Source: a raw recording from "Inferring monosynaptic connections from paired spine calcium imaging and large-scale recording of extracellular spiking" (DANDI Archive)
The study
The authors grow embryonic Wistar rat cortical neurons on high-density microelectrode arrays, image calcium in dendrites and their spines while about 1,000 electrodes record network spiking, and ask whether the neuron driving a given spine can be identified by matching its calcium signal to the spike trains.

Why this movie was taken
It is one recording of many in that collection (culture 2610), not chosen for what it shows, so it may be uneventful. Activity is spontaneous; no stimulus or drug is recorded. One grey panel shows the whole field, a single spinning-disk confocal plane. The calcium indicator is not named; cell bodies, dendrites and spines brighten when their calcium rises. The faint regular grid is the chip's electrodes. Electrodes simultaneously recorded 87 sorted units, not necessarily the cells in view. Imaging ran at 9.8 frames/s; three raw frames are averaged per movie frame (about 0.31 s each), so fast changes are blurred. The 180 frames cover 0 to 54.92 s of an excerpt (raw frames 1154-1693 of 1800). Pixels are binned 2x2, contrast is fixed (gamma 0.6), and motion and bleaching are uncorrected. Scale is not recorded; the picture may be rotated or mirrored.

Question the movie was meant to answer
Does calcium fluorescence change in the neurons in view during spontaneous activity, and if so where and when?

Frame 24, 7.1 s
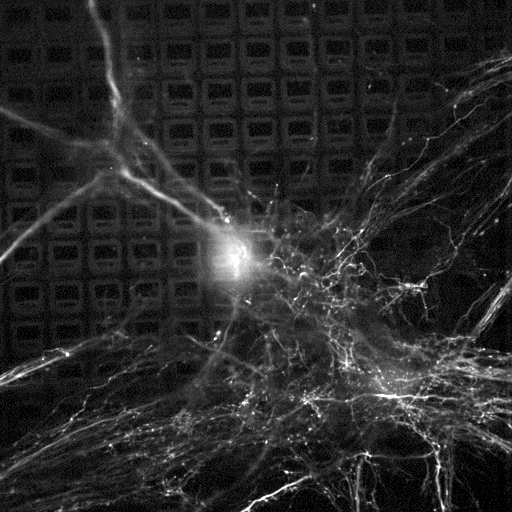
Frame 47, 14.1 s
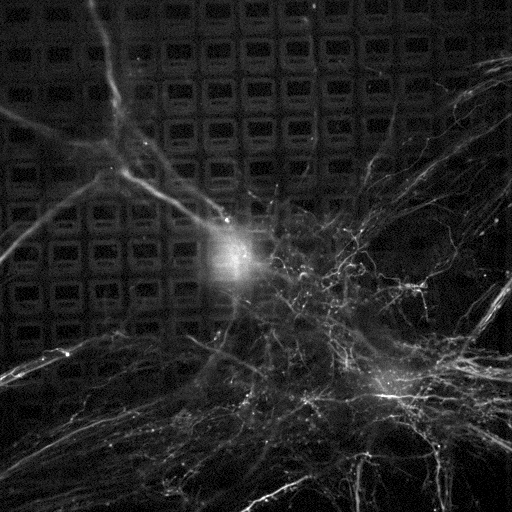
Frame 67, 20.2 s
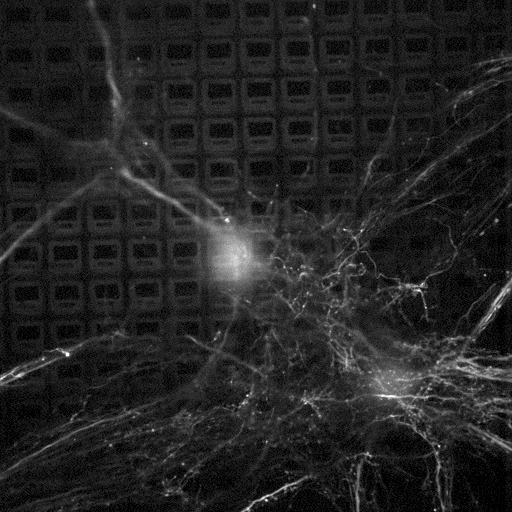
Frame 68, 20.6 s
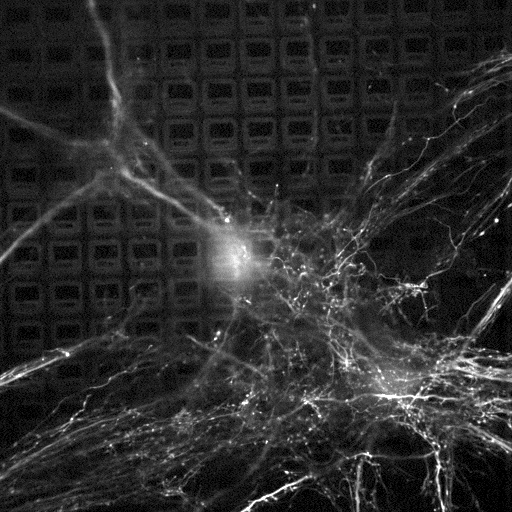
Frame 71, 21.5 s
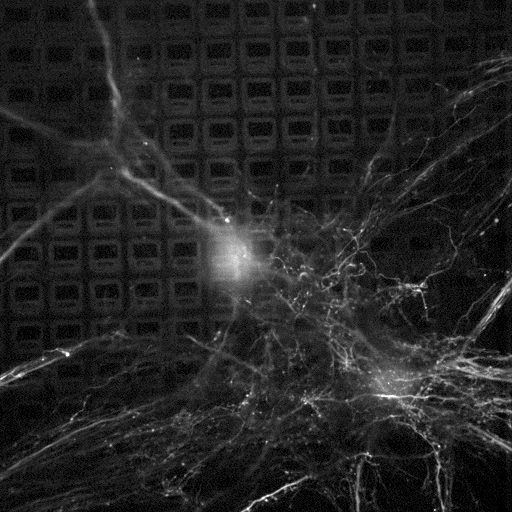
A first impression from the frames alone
Large neuron fires strongly when the network is nearly quiet and hardly at all in several of the largest bursts. Seen: its arbor fills near 0.9, 33.4, 38.0 and 41.1 s with small or no listed population peaks, yet barely changes at 16.9 and 53.1 s (499 and 484 spikes per 0.25 s). Bursts at 10.4, 12.6 and 20.6 s are exceptions, so it is not strictly opposed to the network. Established: cultured neurons usually join network bursts, so such a preference is notable. Inference: it may have intrinsic drive or a small dedicated input group, be inhibited in bursts, enter depolarization block, or be an interneuron.

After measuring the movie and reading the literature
One neuron's response ignores network burst size
In a dish of rat brain cells, one large neuron responded strongly in all 5 of the smallest listed network bursts and at that strength in none of the 7 largest, while nearby fibres grew with burst size; its activity was still timed to network events, and a truly inverse relation is not established.

The strong form of the finding, that this neuron fires more the smaller the burst, is not established. On its left dendrite the rank correlation with spike count is -0.48 over 26 events, but it is not significant in the 21 events above 180 spikes or among events that do not closely follow another, and it becomes +0.16 with both cuts. The basal dendrite and soma of the same cell give no significant relation. The decisive tests (all 1800 frames, a full rate trace, the cell's own unit, GABA-A block) could not be run.

What is seen is narrower and holds. The neuron's calcium rose by 60 units or more in 5 of 5 of the smallest listed events (173 spikes or fewer), 4 of 11 of middle size (243-449) and 0 of 7 of the largest (450 or more); noise is about 2.6. It still rose clearly in 3 of those 7. Three fibre regions in the same field grew with burst size, and the difference from the neuron survives in every subset tested. Nearly all negatively related pixels (2982 of 3076) follow this one neuron.

The network was not quiet when it fired: 83% of its activity lies within 0.36 s of a listed peak, and inside event windows it rises in the same frames as the mesh. Only the 38.0 s rise lacks its own listed peak.

In five other cultures none of 84 bright spots was negatively related, though some were nearly unrelated (lowest 0.07). This is one cell in one clip of one culture.

The best explanation is that bursts have more than one spatial kind and recruit different sub-populations. That cause is inferred. Recent activity, inhibition in large bursts, or poor sampling by 87 units remain possible; depolarization block and a free-running pacemaker are unlikely.

Could processing produce it? Averaging three frames blurs timing to 0.31 s, so a lead or lag is untestable, but it cannot reverse amplitudes between cells. A single plane leaves the soma out of focus and mixes overlapping neurites. Display clipping affects the soma, not the left dendrite. The 540-frame excerpt and a list of peaks only (none below 68 spikes) could create the inverse relation by chance with five small events; they are less likely to create the contrast with the mesh, which was measured on the same events.

Bursts made of differing sub-populations are known in rat cortical cultures (PMC4815764). What is left is one imaged example. The source paper was not found.

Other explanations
1. Sampling of the network: 87 sorted units, mostly of unknown location, may miss local activity, and the small-event effect rests on five events. About 20%. For: inverse relation lost without them. Against: the mesh in view follows the same count at 0.81.
2. Recent activity of the cell or its inputs (adaptation, depression): about 8%. For: the relation weakens when closely spaced events are dropped. Against: no correlation with interval (rho 0.17, p 0.44); strong response at 42.3 s right after 41.0 s.
3. Inhibition or shunting in large bursts: about 8%. For: the dendrite stays dark while fibres around it light. Against: 3 of 7 of the largest bursts still give a clear rise. Needs GABA-A block; cannot be run.
4. Depolarization block: about 1%. It should admit calcium, but the rise is 0 to 12 at 15.5, 16.8 and 23.3 s (inference from established physiology).
5. Pacemaker independent of the network: about 2%. Against: 83% of activity near listed peaks.
6. Artefact: about 1%. Dendrite not saturated; drift tiny; neuropil patch rises 4 units or less; spill would add a positive relation.
Interneuron or pyramidal cannot be told.

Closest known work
Nearest: PMC4815764 (opened, passages read): dissociated rat cortical cultures on a 4096-channel array show repeating burst patterns made of differing sub-populations. Same: bursts recruit different cells. Differs: electrodes only; the passages read do not report one imaged neuron whose response fails to follow burst size. What is left as new is only that single imaged case.
PMC6450901 (opened): strongly and weakly population-coupled neurons in rat motor cortex in vivo. Same: weak coupling exists. Differs: in vivo spikes, not burst-size grading.
PMC4396839 (opened): 14 of 18 regular-spiking subicular cells silent in sharp waves despite mixed EPSP and IPSP. Differs: slice, patch clamp.
PMC4673430 (opened): burst-predicting channels in cortical cultures. Differs: firing before bursts; no lead seen here.
PMC11555060 (opened): HD-MEA and optogenetics, burst-dependent response change and a leader neuron. Differs: no small-burst preference in the passages read.
PMC1857824 (opened): burst statistics in hippocampal cultures; no negative single-cell relation in the passages read.

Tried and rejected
- Wide-window amplitudes assign the 38.0 s rise to the 37.4 s peak; replaced by strict windows; three windows compared (left dendrite -0.48, -0.54, -0.60; above 180 spikes -0.19, -0.24, -0.38, none significant).
- Claim that the rest of the field does the opposite: narrowed to the fibres measured.
- Claim that the response falls with burst size: narrowed to 'does not grow with burst size' after checks.
- Dependence on interval or time: no correlation, though dropping close events weakens the relation.
- Lead of the neuron over the mesh: not seen at 0.31 s.
- Frame-wise correlation inside event windows is positive (+0.67 with mesh); it shows shared timing and counts against independence from the network.
- Active-pixel threshold too strict for two movies (406 and 88 pixels); loosened in a check.
- Automatic spots in a check include neurites, and 34 in the main movie are not 34 cells; used only as a screen.
- Not possible here: full 1800 frames, full population-rate trace, the cell's own unit, patch clamp, GABA-A block.

